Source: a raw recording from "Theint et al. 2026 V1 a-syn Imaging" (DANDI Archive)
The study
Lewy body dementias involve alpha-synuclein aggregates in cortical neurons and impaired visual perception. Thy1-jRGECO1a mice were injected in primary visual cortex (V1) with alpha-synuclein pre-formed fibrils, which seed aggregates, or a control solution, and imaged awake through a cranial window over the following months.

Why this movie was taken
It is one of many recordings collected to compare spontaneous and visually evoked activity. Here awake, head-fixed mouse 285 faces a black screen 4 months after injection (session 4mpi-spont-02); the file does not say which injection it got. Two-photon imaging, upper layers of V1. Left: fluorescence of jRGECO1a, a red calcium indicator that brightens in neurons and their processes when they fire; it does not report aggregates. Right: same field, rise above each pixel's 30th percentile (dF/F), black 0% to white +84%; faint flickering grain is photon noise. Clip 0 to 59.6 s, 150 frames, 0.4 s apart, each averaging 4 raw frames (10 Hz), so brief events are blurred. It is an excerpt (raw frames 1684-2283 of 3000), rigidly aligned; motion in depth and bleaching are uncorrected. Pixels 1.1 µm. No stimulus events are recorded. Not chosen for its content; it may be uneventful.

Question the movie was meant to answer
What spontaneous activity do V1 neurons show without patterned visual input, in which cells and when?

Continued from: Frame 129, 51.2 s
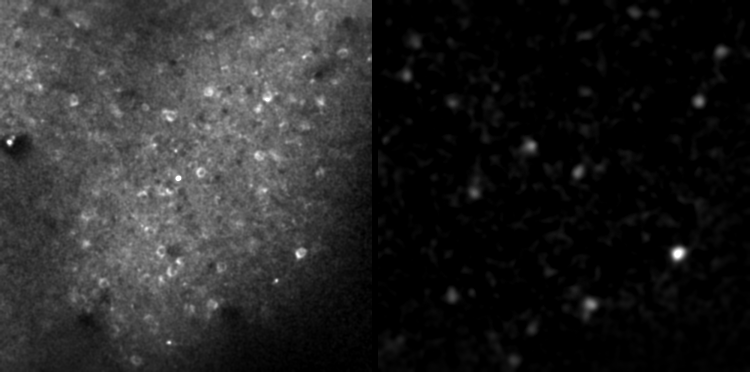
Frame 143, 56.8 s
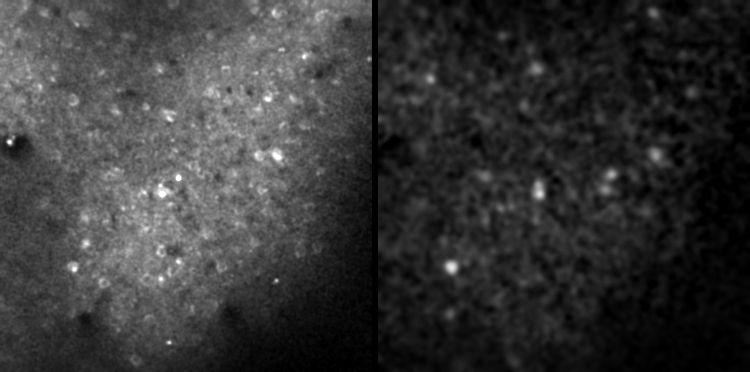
The network passes through a weak broad rise at 54.0 s and a stronger one now, and the flank soma is prominent around both. It shows no clear rise from 51.2 to 53.2 s, when neuropil also dips to about 6% below baseline. It then surges as neuropil rises by 6% at 54.0 s, fires again at 55.2-55.6 s, and peaks at 56.4 s, almost doubled while neuropil is only 3% up. Now neuropil reaches 11% and it stays strong. It therefore often fires within shared episodes but does not need them, and here it leads the rise.

Between these rises, other neurons take brief turns. The lower-right surge at 51.2 s halves by 51.6 s and is gone at 52.0 s, as a short burst should. A soma near the lower edge stays raised through 52.0 s, and the upper-right soma bright at 54.8 s is gone by 56.0 s. At 55.6 s a central and an upper-left soma flare together. The elongated soma right of centre builds from 55.6 s and is still raised, fitting continued spiking.

The touching central pair, visible but weak at 53.2 s, jumps to half above baseline with the neuropil, as it did at 5.6 s, while rings and compact spots stay in place, so shared input probably drives it.

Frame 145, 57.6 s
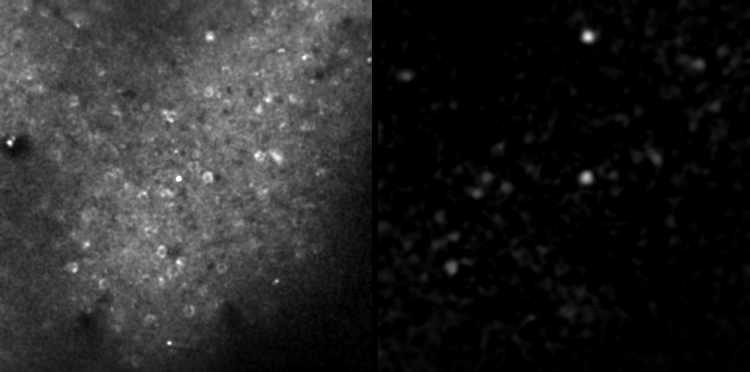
The broad episode ends in two steps, and activity passes to two cells that rise as shared input lapses. At 57.2 s neuropil is lower but still raised and the flank soma is at least as strong as before, probably still spiking. By 57.6 s neuropil is near baseline almost everywhere and that soma keeps only a moderate rise, in place, as its spiking ends.

A central soma builds up against this decline: weak at 57.2 s, then about 60% above baseline as a crisp ring, which suits a burst starting without broad drive. A soma near the upper edge goes from inconspicuous to intense within 0.4 s, which a burst can do. The elongated soma right of centre loses more than half of its rise.

The touching central pair had already dropped to a weak residue at 57.2 s while the flank soma stayed strong. Resting rings and compact spots hold steady, so the pair probably fired only with the peak of the shared input, whereas the flank soma outlasted it. Two close somata left of centre are raised at 56.8-57.2 s and fade, possibly through common input.

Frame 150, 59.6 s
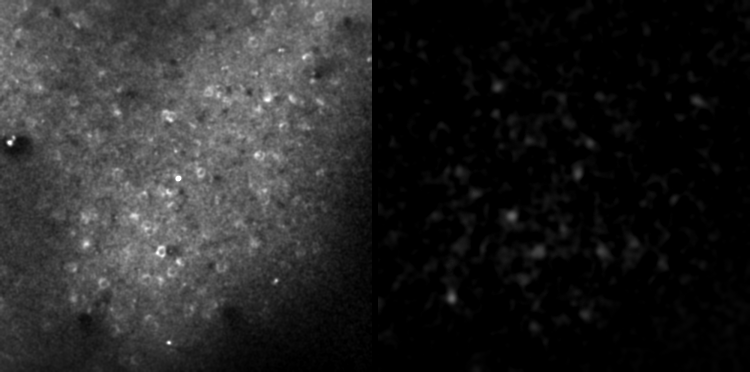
The network passes through one more brief, weak rise and ends the clip nearly silent. Neuropil is near baseline at 58.0 s, reaches only about 5% across most of the field at 58.4 s, lingers mainly on the left and lower side at 58.8 s, and is near baseline now, fitting a short shared input. The close companion below the flank soma rises first, at 58.4 s, and the flank soma peaks at 58.8 s. The companion stays weakly raised after the flank soma has gone, so they may share input without being locked together.

The central soma stays strong at 58.0 s, then fades over two frames, as a burst that tapers off. The upper-edge soma is raised until 59.2 s, with a second peak at 58.4 s, and the compact spots hold steady, so it probably fired at least twice. A lower-left ring flares at 59.2 s and has nearly returned to baseline by 59.6 s; it is the ring that fired strongly near 49 s, so this is probably another short burst.

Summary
Pyramidal neurons in upper V1 integrate recurrent, thalamic and arousal-related input. When they spike, calcium entry brightens jRGECO1a in their somata, while the neuropil pools signal from many dendrites and axons. Here most neurons stayed near baseline as small, changing sets took turns, with near-silence around 9.2, 26.4-27.2, 40.4, 42.0-44.0 and 52.8 s. Broad neuropil rises interrupted this: 16% at 5.6 s, a long episode over 10.8-13.6 s peaking at 23%, and 9-13% rises near 15, 20.0, 28.4-28.8, 44.8, 46.4, 48.4-49.6 and 56.8 s. They fit shared, perhaps arousal-linked, input. Weaker rises favoured the lower left (27.6, 36.0 s) or upper right (31.6-35.2 s).

The lower left flank soma fired repeatedly and was often strongest around these rises, sometimes leading them (27.6, 56.4 s). Other cells fired outside them, such as an upper-right soma (3.6, 22.4, 38.0, 54.8 s) and a central soma (57.2-58.4 s). In Thy1-jRGECO1a mice the signal halves in about 0.11-0.18 s [PMC6181368], so steep falls fit firing that stopped, and rises lasting seconds mean continued spiking.

The tissue clearly left its plane at 10.8-11.6 s, recovering by about 13.6 s, and at 18.4-18.8 s, recovering by about 20.0 s. Compact spots and resting rings show no comparable shift elsewhere, so most abrupt exchanges of cells, including 5.6 s, are real activity.

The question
The movie answers this partly. Without patterned input, V1 neurons show sparse, mostly asynchronous calcium events, with occasional broader episodes that engage neuropil and only some somata. The best cell-specific evidence is the flank soma (14.8-16.0, 23.2, 27.6-28.8, 46.4-48.8 and 54.0-57.2 s), the rounder soma right of centre (47.2-50.0 s), a right-side soma (31.6-32.8 s) and the central soma (57.2-58.4 s). Visible rings with little rise at 21.6 and 42.0-44.0 s show that silence is often real.

Smaller undetected shifts, 0.4 s averaging and missing movement or arousal records leave exact spike timing, synchrony and cause unresolved. One animal with unknown injection cannot show an alpha-synuclein effect.

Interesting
1. Neurons differ in their coupling to the population. After subtracting local neuropil and leaving out the displaced periods, the flank soma correlates with field-wide neuropil at about 0.5, the elongated soma right of centre and the touching central pair similarly, whereas the upper-right soma and two central somata are near 0 despite strong bursts. This resembles the choristers and soloists described in other visual cortex [PMC13171287]. I am moderately sure of the pattern, less of the cause. The full recording with pupil and running data would test it.

2. The largest neuropil rise (11.6 s) came within a second of the largest tissue displacement (10.8 s). The mouse may have moved, and movement may have driven V1: in other mice fidgets recruit many excitatory cells [PMC9512619], yet excitatory cells were largely unresponsive to running in darkness [PMC5030095]. Confidence is low, and focus change may add to the signal. Synchronised video of the animal would test it.

3. At 46.4 s a straight process of more than 100 µm brightened with the flank soma and was gone by 46.8 s without a focus change. Its stretch nearest the soma also brightened in the cell's other surges, so it is probably that cell's dendrite, filled by backpropagating spikes; the distal part stood out only once. Confidence is moderate near the soma and low beyond. A z-stack, then fast volumetric imaging, would test this.

4. Very bright compact spots, one inside a dark, vessel-like patch at the left edge, persist from 0.0 to 59.6 s and dim mainly when the tissue shifts. They are probably jRGECO1a accumulated in lysosomes, known in these lines [PMC6181368], though lipofuscin or a perivascular cell is possible for the one at the vessel. Spectral imaging and post-mortem staining would distinguish these.

